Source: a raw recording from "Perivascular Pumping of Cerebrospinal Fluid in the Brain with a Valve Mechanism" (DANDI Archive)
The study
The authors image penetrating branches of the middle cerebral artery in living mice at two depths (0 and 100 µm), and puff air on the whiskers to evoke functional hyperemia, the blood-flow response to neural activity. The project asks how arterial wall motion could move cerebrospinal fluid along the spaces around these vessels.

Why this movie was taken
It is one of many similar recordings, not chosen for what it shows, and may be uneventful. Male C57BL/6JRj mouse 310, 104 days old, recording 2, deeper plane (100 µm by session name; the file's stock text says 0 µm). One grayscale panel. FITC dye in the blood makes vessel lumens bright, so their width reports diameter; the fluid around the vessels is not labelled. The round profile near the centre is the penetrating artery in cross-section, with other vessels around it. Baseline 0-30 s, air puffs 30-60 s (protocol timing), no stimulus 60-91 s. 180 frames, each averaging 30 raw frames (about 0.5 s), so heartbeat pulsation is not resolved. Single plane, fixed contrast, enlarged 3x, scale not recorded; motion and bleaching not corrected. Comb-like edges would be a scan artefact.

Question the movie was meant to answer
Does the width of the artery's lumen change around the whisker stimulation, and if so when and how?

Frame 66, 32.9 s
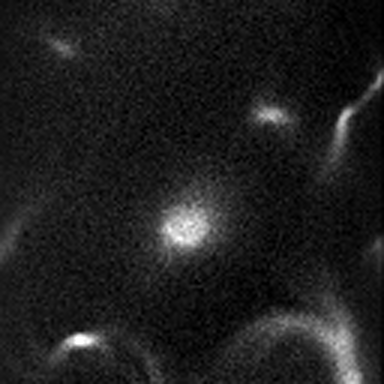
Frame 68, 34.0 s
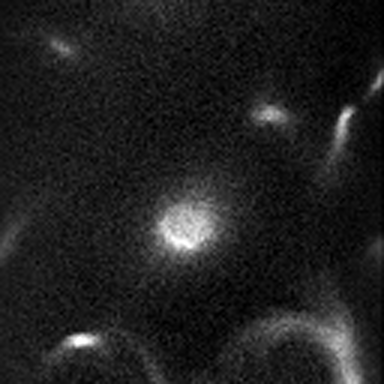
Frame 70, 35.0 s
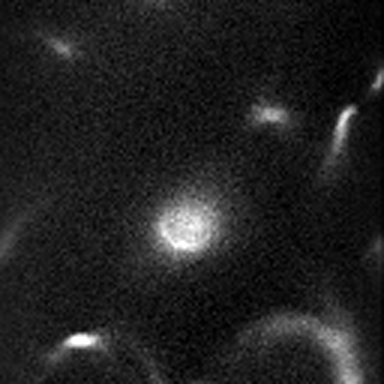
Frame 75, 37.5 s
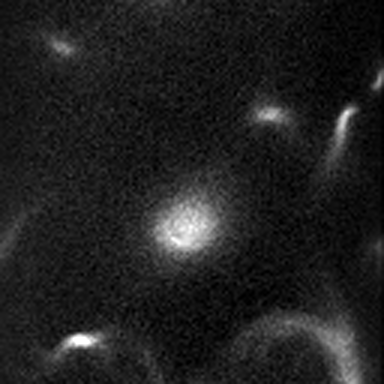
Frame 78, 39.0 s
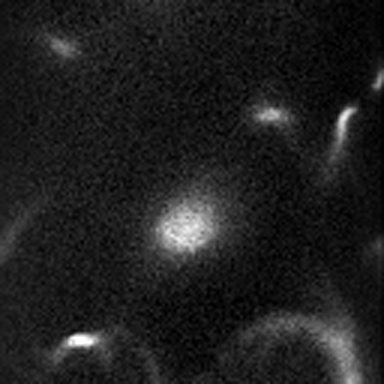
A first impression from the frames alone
One impulse-like dilation that ends while the puffs are still scheduled. The lumen widens within about 2 s to 20-23% above baseline. It decays smoothly from about 37 s and is at rest by about 50 s, some 10 s before the scheduled puff end, with no plateau, second rise or offset response (seen). In awake mice a 30 s whisker stimulus usually gives a late, partly astrocyte-dependent phase (established, cited in the notes). The shape is what one brief dilator pulse followed by passive return of smooth muscle tone would give, as if only the first puffs counted (inference). The notes report that five other recordings show further dilations during the puffs, so this may be a trial in which the late component failed rather than a vessel that lacks it.

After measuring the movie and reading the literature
One brief artery widening, over before puffs end
In one of six recordings a mouse brain artery widened by about a quarter only once, just after whisker puffs were due to start, and was back to its resting width about ten seconds before they were due to stop, whereas each of the other five showed one to three further widenings; why this one had none is untested.

What could not be tested comes first. There is no puff log, whisker video, behaviour or calcium signal, so the cause of the missing later response is open. Only its time course is shown.

The first reader saw a penetrating artery that dilates once and recovers while puffs should still be running. The pixels confirm it. The lumen is at baseline at 32.9 s, about 24% wider at 35.0 s (30% with a fixed threshold), and relaxes with a time constant near 6-7 s. From 50 to 60 s it is at baseline (-0.2±0.4 and 0.0±0.4%). Two of three methods put any added dilation between 42 and 64 s below about 1.5%; the third is too noisy to say. Drift is under half a pixel and the change is a ring, so this is real dilation. Averaging raw frames to 0.5 s could not produce or hide an event lasting seconds.

The first dilation rises fastest at 33.2-33.7 s in 6 of 6 recordings. That ties it to the stimulus, and means a response about 3 s after nominal puff start, or a late start. The single-event course is 1 of 6. The other five contain eight later dilations, one of which, in mouse 310 recording 1, depends on the method. Their times do not align between recordings (p = 0.73), though eight events give little power.

If later events vary by chance, a trial with none has a probability of about 0.2-0.36, and one such trial among six is expected. But dilations are almost confined to the puff period: by half-maximum at the 5% threshold, 14 there, 1 smaller one in six baselines, none after 63.5 s. That suggests the puffs drive the later events too, so a train that stopped early or missed the whiskers remains a serious rival, and I raised its probability. The reader's 'late component failed' is compatible: the sister recording at the same nominal depth, which shares landmarks, does show a second dilation. One brief dilator pulse, passive return and an astrocytic late phase are untested; half-decays vary from 2.0 to 7.6 s.

The nearest known result is PMC9780254: 30 s puffs give an early peak and a late astrocyte-sensitive rise in averages, and NMDA receptor block leaves a quick return after the first peak. PMC13138759 already describes repeated stepwise dilations. The source paper could not be read. What is left is one more trial-level case, and a limited caution about averaging: 3 of 5 recordings fall back to the baseline range between pulses, but 2 of 5 do not.

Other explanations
1. Puffs stopped, missed the whiskers, or were delivered irregularly between trials (about 0.3, raised after). For: later dilations were confined to the puff period, and their times differ between recordings. Against: the record describes one 30-60 s protocol; onset here is normal. The half-decay here (5.1 s) is longer than this mouse's recording 10 (3.0 and 2.5 s), but m309 also has 5.1 s, so this does not decide.
2. Specific failure of an astrocyte- or NMDA-receptor-dependent late phase (about 0.1). For: PMC9780254 reports quick return after the first peak with AP5. Against: no calcium or drug data; the late part in the sister movies is mostly separate pulses.
3. Motion, focus or bleaching artefact (<0.02). Against: ring-shaped change, three methods agree on the first event, field shift at most 0.4 px.
4. Spontaneous vasomotion at onset (<0.02). Against: locking in 6 of 6. Possible for later events, but only 1 of 6 baselines has a comparable event and it is smaller (6.1% rise in 2 s, m309).

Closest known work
Nearest: PMC9780254 (opened), 30 s puffs in awake mice, penetrating arterioles. Same: fast dilation peaking within the first 5 s; with AP5 the diameter returned to baseline quickly after the first peak, the shape seen here. Differs: untreated averages show a progressive late phase; here one untreated trial shows none. What is left as new is only this single-trial case.
PMC13138759 (opened): modelling paper stating that stepwise dilations may cycle two to three times in 30 s of stimulation, and that later astrocyte endfoot events are absent in some published datasets. This anticipates the discrete later pulses and their variable number. Differs: simulation and reinterpretation.
PMC7758506 (opened): 5 s puffs evoked arteriole dilation in 74% and endfoot calcium in 48%; trial variability, shorter stimulus.
PMC9010417 (opened): locomotion alters sensory-evoked responses; no locomotion data here.
PMC7441569 (opened): arteriole dilations to brief activity take 1-3 s to peak, last several seconds and can exceed 20%; same size and kinetics.
PMC3100929 tried, not in the open collection. PMC8270975 and PMC12886521 appeared in searches and were not opened.

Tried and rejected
- Hidden second dilation: none above about 1.5% (2 s mean) by half-maximum or fixed threshold; the steepest-edge method is too noisy to add.
- Post-stimulus undershoot: not kept, methods disagree.
- Flickering capillary link as cause or z-shift marker: also flickers without dilation.
- One common impulse response: NNLS with this trial's shape finds one main impulse here (32.4 s) and several elsewhere, but extra small impulses in m309 show that event shapes differ; end-of-trace impulses are edge effects.
- Strictly passive relaxation: half-decay ranges from 2.0 to 7.6 s over 14 events, so passivity is not established.
- Later events aligned to a common puff pattern: not found (p = 0.73), with low power.
- The first version's claim that a smooth late phase is absent from most single traces: narrowed, since 2 of 5 have raised troughs.
- A check failed on a function argument and a check stopped part-way; both analyses were completed in checks.

